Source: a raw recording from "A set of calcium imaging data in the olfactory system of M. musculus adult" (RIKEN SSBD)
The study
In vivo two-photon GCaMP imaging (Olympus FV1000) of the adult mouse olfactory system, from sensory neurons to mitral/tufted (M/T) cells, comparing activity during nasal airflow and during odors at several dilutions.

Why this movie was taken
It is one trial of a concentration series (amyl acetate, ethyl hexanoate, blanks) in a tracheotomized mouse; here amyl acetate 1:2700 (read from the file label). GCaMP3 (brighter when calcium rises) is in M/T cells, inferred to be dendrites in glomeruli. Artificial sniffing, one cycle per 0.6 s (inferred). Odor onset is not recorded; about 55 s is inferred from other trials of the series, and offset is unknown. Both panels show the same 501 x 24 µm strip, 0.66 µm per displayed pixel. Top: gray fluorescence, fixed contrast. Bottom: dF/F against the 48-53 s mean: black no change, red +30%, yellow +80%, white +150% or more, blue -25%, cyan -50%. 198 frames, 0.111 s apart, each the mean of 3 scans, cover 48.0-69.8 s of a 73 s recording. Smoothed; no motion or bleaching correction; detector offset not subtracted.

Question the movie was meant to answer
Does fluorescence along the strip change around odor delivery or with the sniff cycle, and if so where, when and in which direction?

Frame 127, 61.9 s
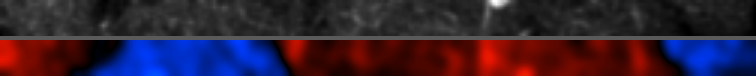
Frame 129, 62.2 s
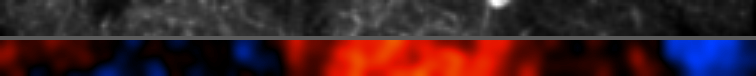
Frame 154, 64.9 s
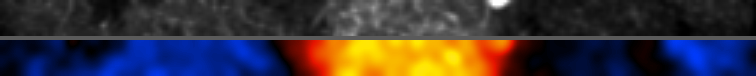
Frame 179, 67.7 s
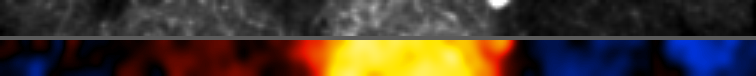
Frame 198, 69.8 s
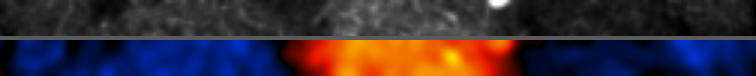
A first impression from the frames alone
One glomerulus has a second excitation, built up sniff by sniff, that lasts to the end of the movie. Seen: M/T calcium in this territory falls to baseline between sniffs at 58-61 s. It jumps to about 33% at 62.2 s, grows over about five sniffs to 96% at 64.7 s, then cycles at about 50-98% until it begins to ease near the end. The wave fills the glomerulus and stops at its borders while all other territories stay near or below baseline. Its sniff swing, about 40 points, is several times its pre-odor swing, so it looks like an amplified sniff response on a raised floor. Background and notes: a 1:8100 trial repeats it and a blank does not. Inference: besides a network rebound or disinhibition, the sensory neurons of a sensitive receptor may be driven into depolarization block during odor and resume firing as lingering odor falls into their working range. That would explain a brief onset burst, a weak middle and a strong late response in one glomerulus. Odor offset is itself only inferred.

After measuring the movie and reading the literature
One smell-map unit fires again after odor ends
In one unit of one mouse's smell map, output-cell calcium flared when an odor arrived, faded while the odor was probably still on, and climbed again sniff by sniff at about the time neighbouring units switched off; this happened strongly in three of four odor trials and not in the one blank, and its cause was not tested.

Deciding tests first: none could be run. There is no sensory-axon signal, odor trace, valve time, varied odor duration or stopped airflow in these files. The event is seen; its cause is inferred.

What is seen. One glomerulus responds twice. When odor arrives at about 55 s, its mitral/tufted calcium jumps to 91%, then fades to a sniff ripple with a mean of 10%. From about 61.7 s it climbs again sniff by sniff (peaks 27, 50, 67, 78, 89, 97%), cycles between about 50 and 99%, and eases slightly before the movie ends. The gray panel gives the same trace, drift is under one pixel, and the same neuropil texture lights up (r=0.87). Averaging and blur could soften the wave but not make it.

Counts. The second wave is strong in 3 of 4 odor trials, weak in 1 of 4 (ethyl hexanoate 1:8100), and absent in the single blank. It matches or exceeds the onset burst in 2 of 4. All this is one glomerulus in one mouse, one trial per condition.

What it may mean. In ethyl hexanoate 1:100 the glomerulus loses its sniff ripple (0.5% against 4.1% before odor) while two neighbours pulse at 14 and 27%. In 2 of 2 odorant pairs, stronger odor gives a deeper middle. This suits a sensitive receptor driven beyond its working range, recovering as odor clears. But a bulb circuit that inhibits this glomerulus and lets go at offset does almost as well: in 4 of 4 odor trials the return begins at or after a neighbour's half-fall.

Against the block reading: amyl acetate 1:8100 does not return earlier than 1:2700 and its wave is larger; ethyl hexanoate 1:8100 barely returns; the plateau needs about 7 s of lingering odor; the phase recovery I first counted in its favour is shared with another glomerulus in both amyl acetate trials; and in ethyl hexanoate 1:100 the returning rhythm stays near antiphase instead of sliding back. Trial order may also matter. I put peripheral block or adaptation at 42% and a bulb circuit at 38%; a mixture is plausible.

Print. The nearest paper I opened, PMC11908152, reports sensitive M/T glomeruli that respond less at higher concentration. Occasional mitral off-responses and OFF juxtaglomerular cells are also known. What I did not find is a whole glomerulus with a sniff-locked wave lasting seconds after odor. The likely source paper was not found and two key sensory-neuron papers could not be opened, so I call it a new case of a known kind.

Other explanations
1. Bulb circuit (about 38%): intra- or interglomerular inhibition holds the glomerulus down and is released at offset. For: in 4 of 4 odor trials the return begins at or after a neighbour's half-fall: g4 61.8, 61.7, 63.8, 61.1 s against target 10% rise 61.8, 62.1, 65.6, 62.8 s (Aa 1:2700, Aa 1:8100, Ehx 1:100, Ehx 1:8100). Inhibition growing with concentration is published for sensitive M/T glomeruli (PMC11908152). It can also explain the dose order and loss of sniff swing. Against: release alone should restore the pre-odor swing, not four to nine times it for about 7 s; Ehx 1:8100 releases neighbours but gives little. Lingering odor plus released inhibition is a plausible mixture and cannot be separated here.
2. Raised gain to plain airflow after odor (about 12%): late phase in both Aa trials is within about 20 degrees of pre-odor with a swing of four times or more. Source of the gain unknown; the next blank shows only a 3% swing.
3. Second odor pulse or valve contaminant (about 6%): other large glomeruli stay off and the blank has no wave; no valve record exists. The blank's g5 dip at about 55.5-62 s (-10 to -17%) hints at a delivery window, but g5 also wanders before it.
4. Motion, focus, bleaching or scaling (about 2%): see observation details.

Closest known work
Nearest opened: PMC11908152 (passages). Awake mouse M/T glomeruli; sensitive glomeruli often respond less as concentration rises, modelled by intra- and interglomerular inhibition. Same: sensitive glomerulus, weaker response to stronger odor. Left as new: a second, sniff-locked wave of the whole glomerulus after odor. 
PMC4219419 (passages): mitral cells occasionally show off-responses; none in almost 1000 tufted cell-odor pairs. Same: M/T excitation after odor. Differs: single cells, no sniff-resolved build-up in what I read. 
PMC3578271 (passages): juxtaglomerular cells with transient OFF responses to isoamyl acetate, latency following stimulus duration. Differs: cell type and duration. 
PMC6397952 (passages): some M/T cells respond to concentration decrements. 
PMC8369031 (passages): review; sensory-neuron spiking in vitro attenuates and disappears at higher concentration or pulse rate (Ghatpande and Reisert 2011); Lecoq 2009 is its exception among glomerular-input studies. Both originals unavailable. 
PMC9925048 (passages): locust receptor neurons with an offset motif. 
PMC3610170 (passages): awake offset signals can come from sniff bursts; the sniff here is artificial and regular (1.67 Hz). 
PMC5890244 and PMC6175855: the keyword passages held nothing on an after-odor wave. 
Depolarization-block papers in fly and mouse are recalled leads only; searches 15 and 16 did not return them.

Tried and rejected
Rejected as causes: display scaling, drift, repeated frames, saturation, halo. 
Withdrawn after the check: using the phase slide as evidence for the target's own recovery. It is shared with g2 in both Aa trials and absent in Ehx 1:100. 
Failed: a simple washout rule in which weaker odor returns earlier (Aa pair). 
Not separable: trial order. The target's pre-odor swing is 11, 6, 3, 4, 11% in trials 15, 16, 17, 18, 22, while g2 stays near 22%, so earlier trials may affect later ones. 
Unreliable: g1 in the Ehx trials, shifted 12-13 px and cut near the edge; phases where the swing is below about 3%.

